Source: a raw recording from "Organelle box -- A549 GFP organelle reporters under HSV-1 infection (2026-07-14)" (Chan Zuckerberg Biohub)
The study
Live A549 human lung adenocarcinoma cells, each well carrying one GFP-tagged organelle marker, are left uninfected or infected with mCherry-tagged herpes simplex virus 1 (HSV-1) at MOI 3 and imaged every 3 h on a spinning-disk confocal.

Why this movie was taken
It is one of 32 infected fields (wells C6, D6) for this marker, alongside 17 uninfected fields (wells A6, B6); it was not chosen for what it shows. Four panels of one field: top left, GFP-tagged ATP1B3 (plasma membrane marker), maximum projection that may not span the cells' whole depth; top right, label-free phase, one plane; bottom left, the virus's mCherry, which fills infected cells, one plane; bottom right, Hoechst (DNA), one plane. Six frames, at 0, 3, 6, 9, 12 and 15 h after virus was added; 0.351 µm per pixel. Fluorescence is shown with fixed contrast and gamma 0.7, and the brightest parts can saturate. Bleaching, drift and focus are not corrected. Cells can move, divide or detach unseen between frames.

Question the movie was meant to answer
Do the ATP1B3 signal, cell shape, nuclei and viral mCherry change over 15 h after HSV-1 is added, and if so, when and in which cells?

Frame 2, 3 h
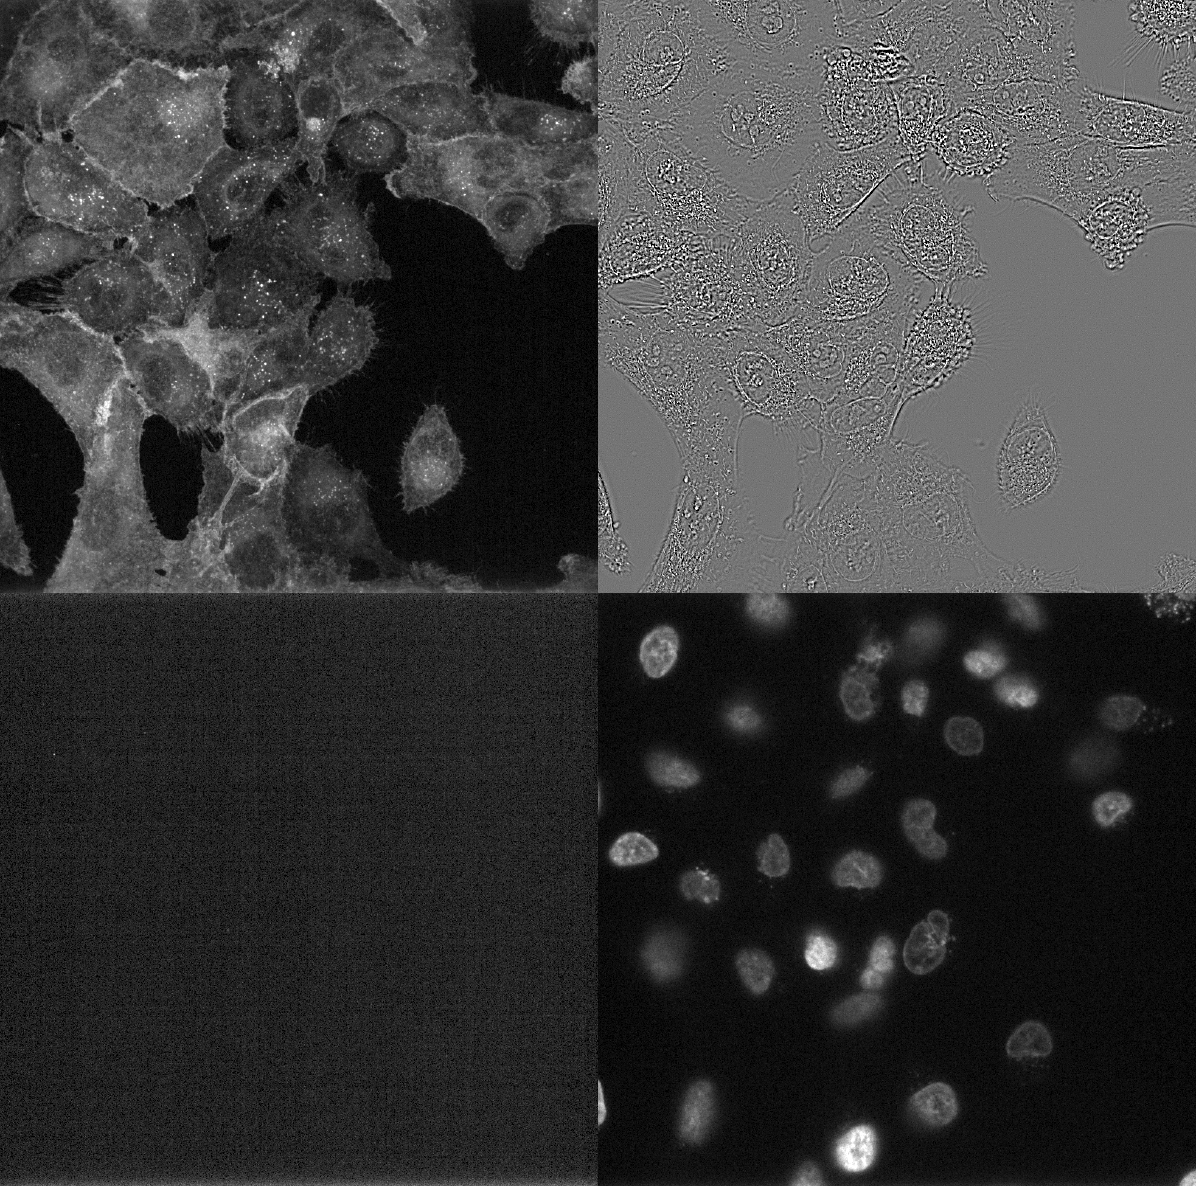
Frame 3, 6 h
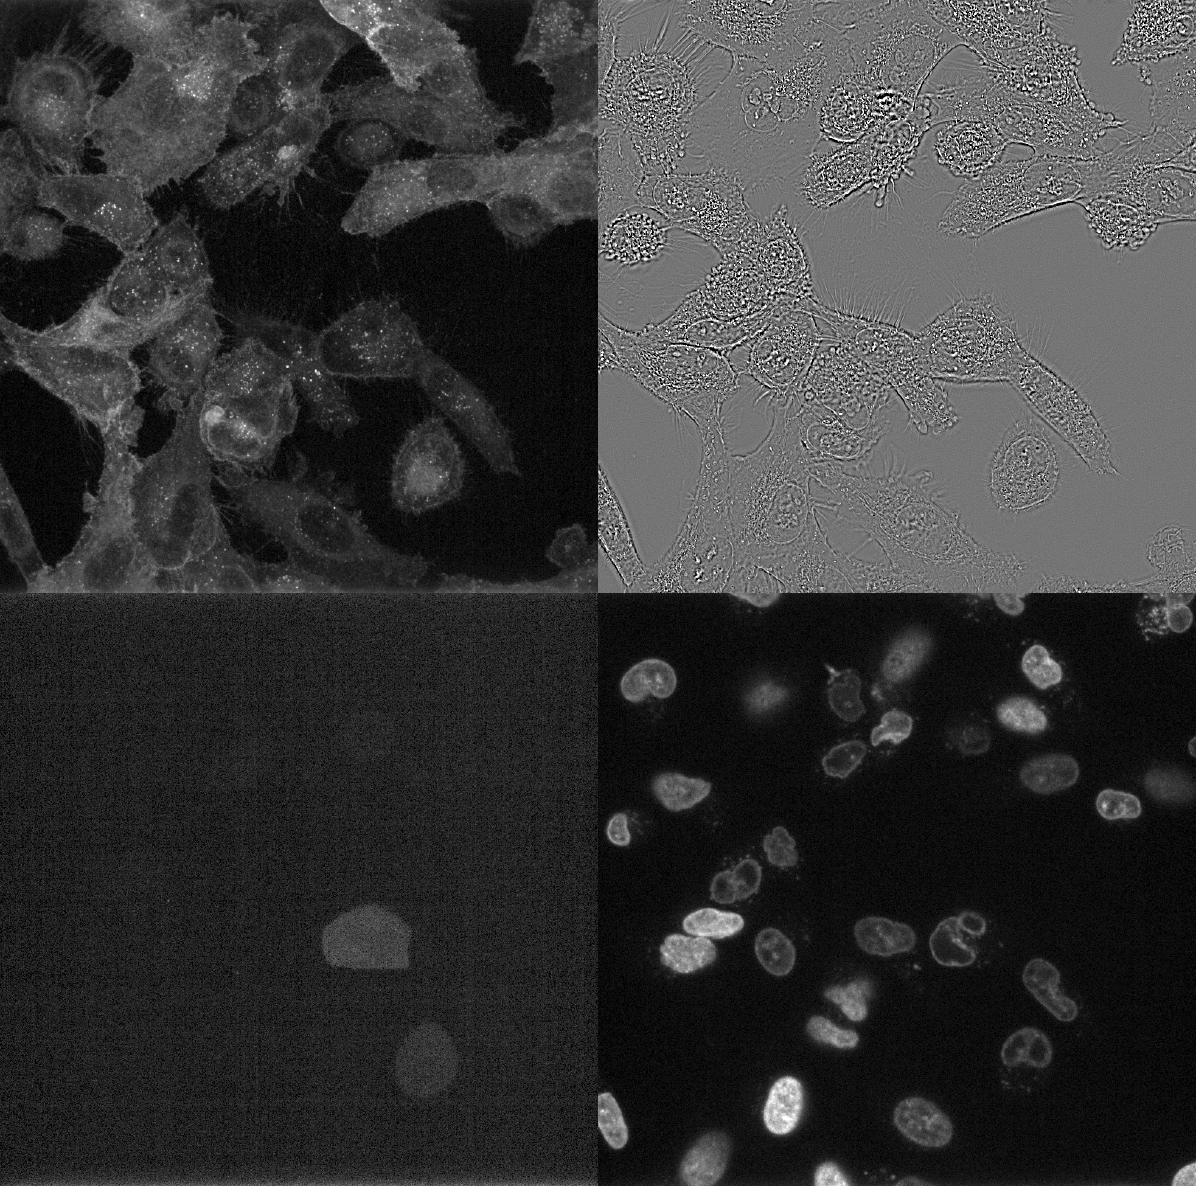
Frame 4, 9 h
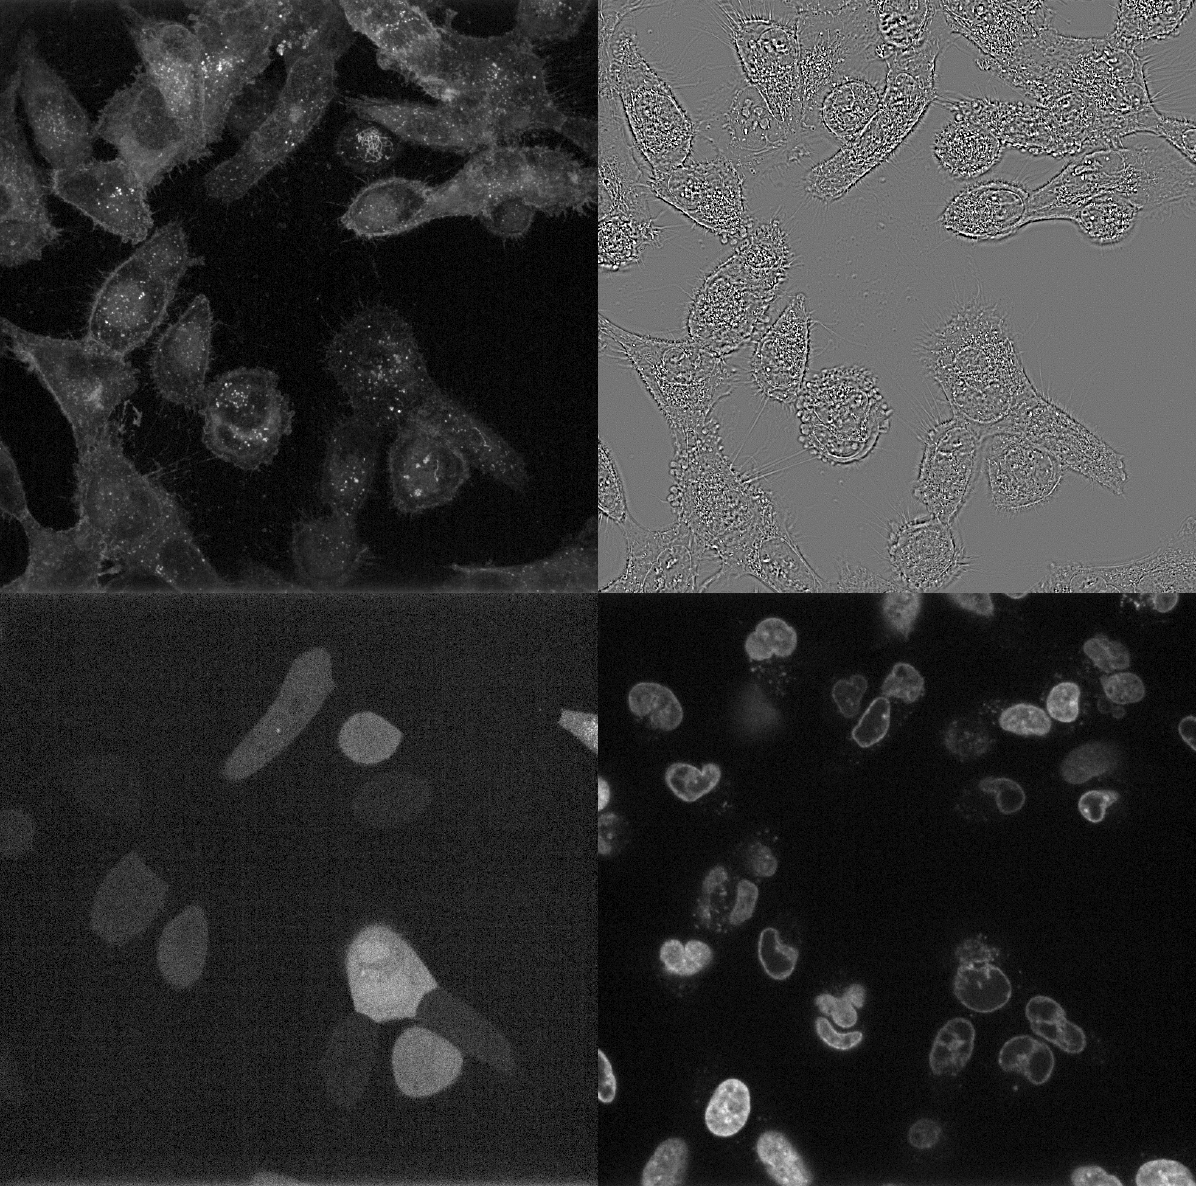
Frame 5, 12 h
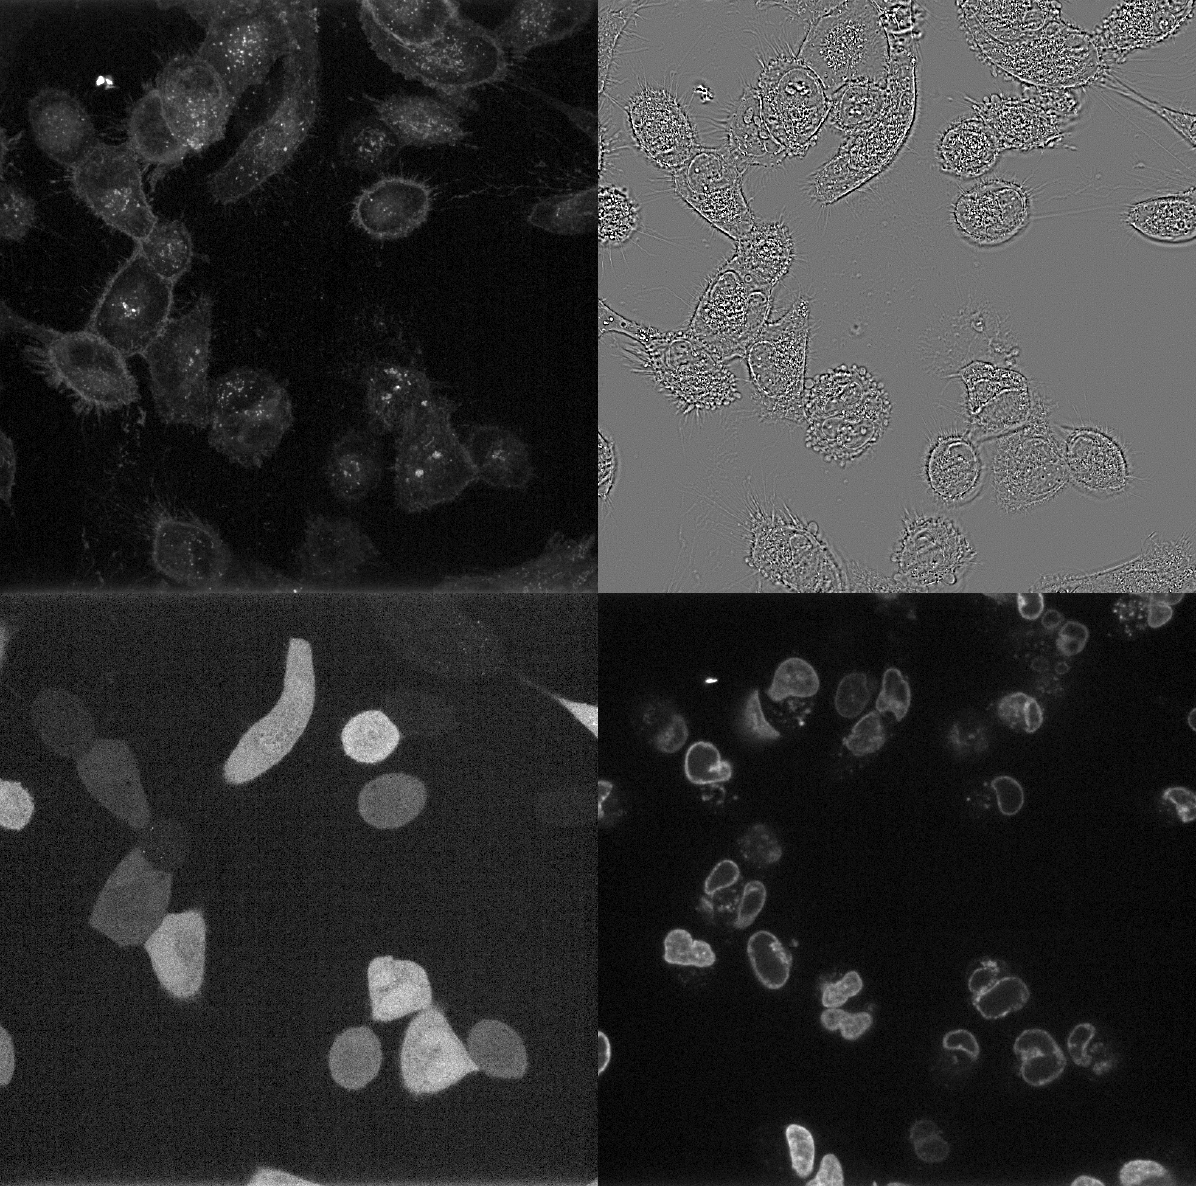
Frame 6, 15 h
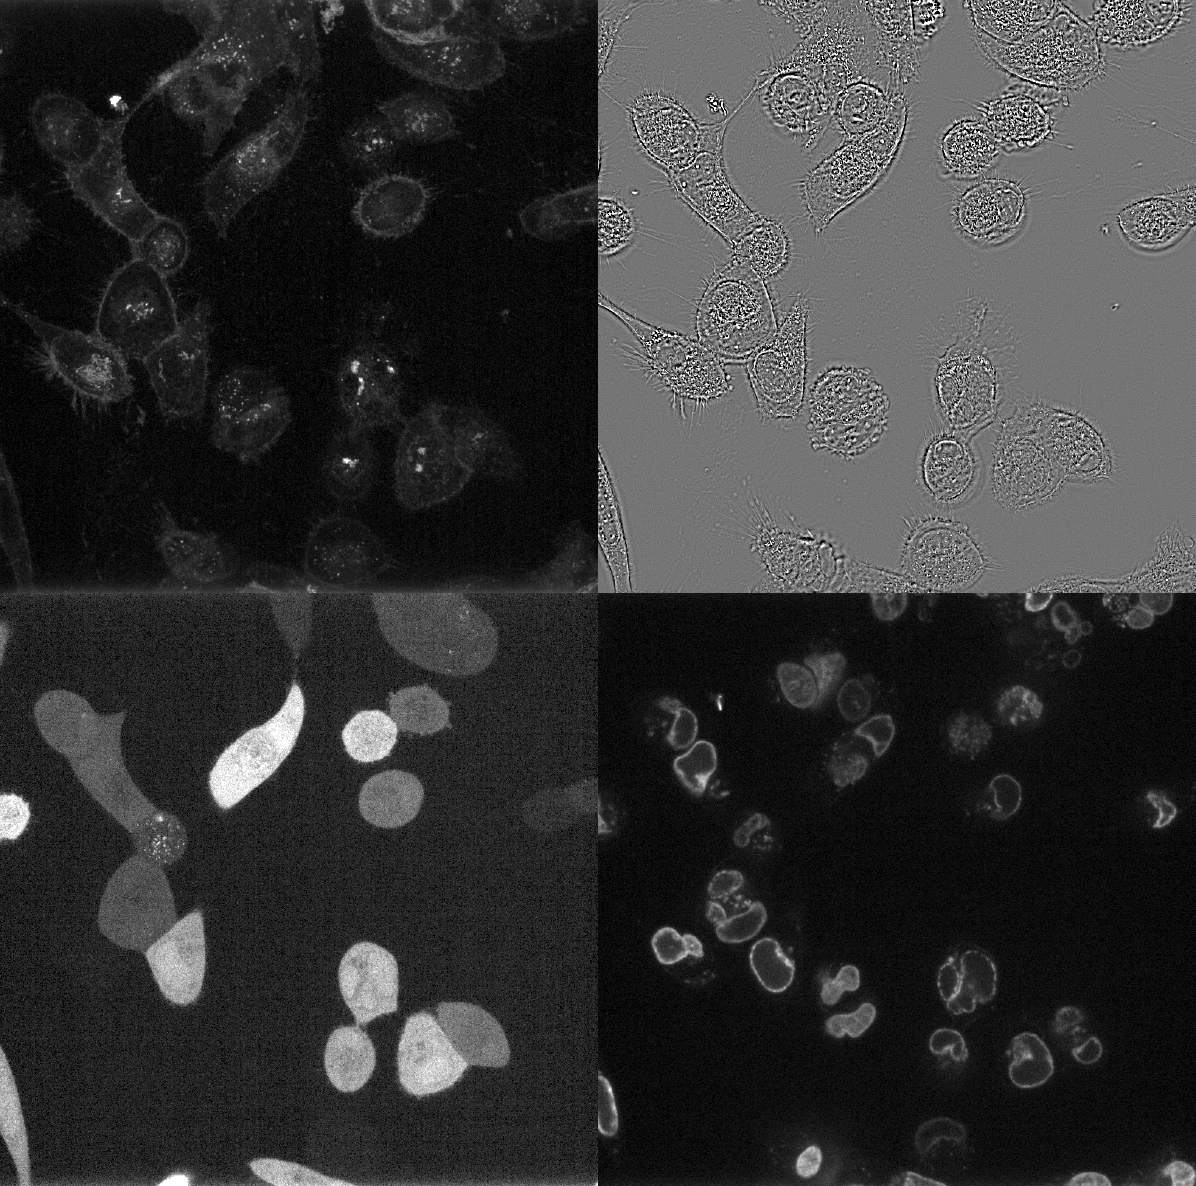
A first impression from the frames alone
ATP1B3 condenses into a few bright juxtanuclear bodies while it fades from the cell surface. Seen: scattered puncta at 9 h give way to a few large, bright bodies by 15 h, with a roughly threefold rise in peak in these two cells, while their surface signal is dim. Bleaching or thinner membrane overlap can lower surface signal but cannot make local peaks rise. Established: ATP1B3 needs the secretory pathway to reach the surface, and HSV-1 remodels Golgi and endosomal membranes late in infection for envelopment. Inference: the pump subunit is either retained during export or internalised and concentrated, possibly in membranes that also serve virus assembly. Losing surface pump could affect cell volume and ion balance. Rounding could stack existing vesicles in the projection and explain part of the rise.

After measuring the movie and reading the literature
Some herpes-infected cells clump existing sodium-pump spots
In about a quarter of cells visibly taken over by herpes simplex virus at 15 hours (16 of 69 nucleus-based regions), the scattered internal dots labelled by a sodium-pump subunit are reduced to a few coarse clumps near the nucleus, but the dots were there from the start and their summed signal does not build up.

The tests that would settle this claim could not be run here: organelle markers, a surface-label chase, untagged infected cells, and the archive's 3D stacks. What follows is a description, with the mechanism untested.

ATP1B3 is a sodium-pump subunit marking the cell surface, but in these A549 cells it also shows internal puncta at 0 h, before viral mCherry appears, and in uninfected wells. In three of four outlined cells of this field the puncta reduce to a few coarse bodies beside or over the nucleus while the surface dims; the fourth shows no such bodies. The claimed threefold peak rise holds only for the small round cell from 12 to 15 h; the earliest-infected cell rises 1.2-fold and already had a large juxtanuclear cluster at 0 h.

Counted per nucleus, the pattern of few spots with at least one clump appears in 16 of 69 mCherry-positive regions at 15 h, against 1 of 39 mCherry-low regions, 2 of 79 uninfected regions and 1 of 108 at 0 h. Clumps occur in all four infected fields, from two wells. With equal spot number, spots in mCherry-positive regions carry more signal (4064 against 1880 and 1757). This supports an association with advanced infection, in a minority of cells.

Several measurements go against the first reader's reading. Clumps of this size are commoner at 0 h (46 of 108; uninfected 26 of 52) than at 15 h (21 of 69). The summed spot signal per region falls from 58.7k to 10.6k, below uninfected cells at the same time (16.6k). Field-level size fractions overlap between infected and uninfected wells. So the pump is not shown to accumulate; selective loss of small puncta and gathering of the rest both fit.

The GFP panel is a maximum projection, so stacking could merge vesicles. It is not the likely whole cause: clumps are commoner in larger footprints (16 of 34 against 5 of 35), and one outlined cell kept its area from 3 to 15 h while going from 18 spots to 2. Footprints are imperfect, and no rounded uninfected cells were available. Three-hour gaps prevent following vesicles.

Extranuclear Hoechst signal overlaps the spots in infected cells (frac>15 of 0.10-0.35 at 15 h against 0.02-0.06 shifted), and at most 0.09 of spots in uninfected fields. Dye in acidic organelles, viral DNA and autofluorescence are all possible.

The nearest paper opened, PMC7948757, already reports endosomes and lysosomes gathering beside the nucleus in HSV-1 infection; PMC9262197 found more, but narrower, vesicles there. What is left as new is only that ATP1B3-positive spots show a similar pattern in some A549 cells.

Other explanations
1. Selective loss or fading of small puncta below detection, leaving the brightest, about 15%. For: spot counts and sums fall everywhere, uninfected included. Against: signal per spot rises in mCherry-positive regions (3282 vs 2095 at 6 h) but not in mCherry-low (1746); largest body grows in A and C.
2. Retention or internalisation of ATP1B3 into assembly membranes (first reader), about 10%. For: surface falls; spot sum recovers two- to fourfold from the 6 h minimum in A and B, and C gains 16k to 40k from 9 to 15 h (its 0 h value unknown). Against: median per-region sum falls to 10.6k; no net gain over 0 h in A or B; no viral glycoprotein.
3. Rounding/stacking in the projection alone, about 8%. Against: clumps are commoner in larger footprints (16 of 34 vs 5 of 35; area vs signal per spot rho 0.36, p 0.003), and B goes 18 to 2 spots at 5.7k to 5.9k px from 3 to 15 h. For: B halved in area from 0 to 3 h; A shrank; the region is capped at 25 px around the nucleus, so footprint is imperfect.
4. Autofluorescent lysosome/lipofuscin or viral-DNA-rich material, about 7%. For: weak tag; late Hoechst overlap. Against: no Hoechst excess at 0 h, no consistent mCherry excess.
Dimming alone: bleaching and lost overlap may contribute; uninfected field medians fell 15-19%, less than the infected fall.

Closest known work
PMC7948757 (opened), nearest: in HSV-1-infected fibroblasts early endosomes (Rab4a, EEA1) and lysosomes (SiR-lysosome) move to the juxtanuclear region, gather near gC-rich membranes, then disperse late. Same: juxtanuclear gathering of endocytic organelles. Differs: cell type, no ATP1B3, no spot counts; late dispersal, where A, B and C still have clumps at 15 h. Left as new: only that ATP1B3-GFP-positive spots in A549 cells show a similar pattern in a minority of regions.
PMC9262197 (passages read): more juxtanuclear vesicles but smaller mean width in infected cells. Same: concentration. Differs: no protein marker; narrower vesicles do not support fusion into larger ones.
PMC11265375 (passages read): glycoprotein retrieval from the surface; epithelial assembly sites dispersed and peripheral, which speaks against a single juxtanuclear assembly body in A549-like cells.
PMC7539533 (passages read): UL56-dependent surface loss of several host proteins at 6 h; passages found do not name ATP1B3, supplementary tables not checked.
PMC11360054, PMC6121263 (search entries only, not opened): pump inhibition and HSV-1, no localisation seen.

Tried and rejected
A check (mask-limited peak finding) gave false zeros in mCherry-low cells and was discarded for a check. A check (strict large compact spots): 2-5 per infected field at 15 h, 0.32-0.52 per 10,000 px vs 0.03-0.06 uninfected, but 0 h values (0.03-0.39) overlap, and D6_6 included edge pixels of a saturated dying cell; not leaned on. GFP bleed-through into Hoechst rejected (0.4 vs 0.0 at 0 h). The per-nucleus test was added at revision and its thresholds were set once, but the combined "few and clumped" class was chosen after seeing a check, so it is exploratory. Lobed infected nuclei may be split into two regions, which lowers spots per region; regions are not full cells. mCherry-low regions may be early infected and are not uninfected controls. Hand outlines carry error.

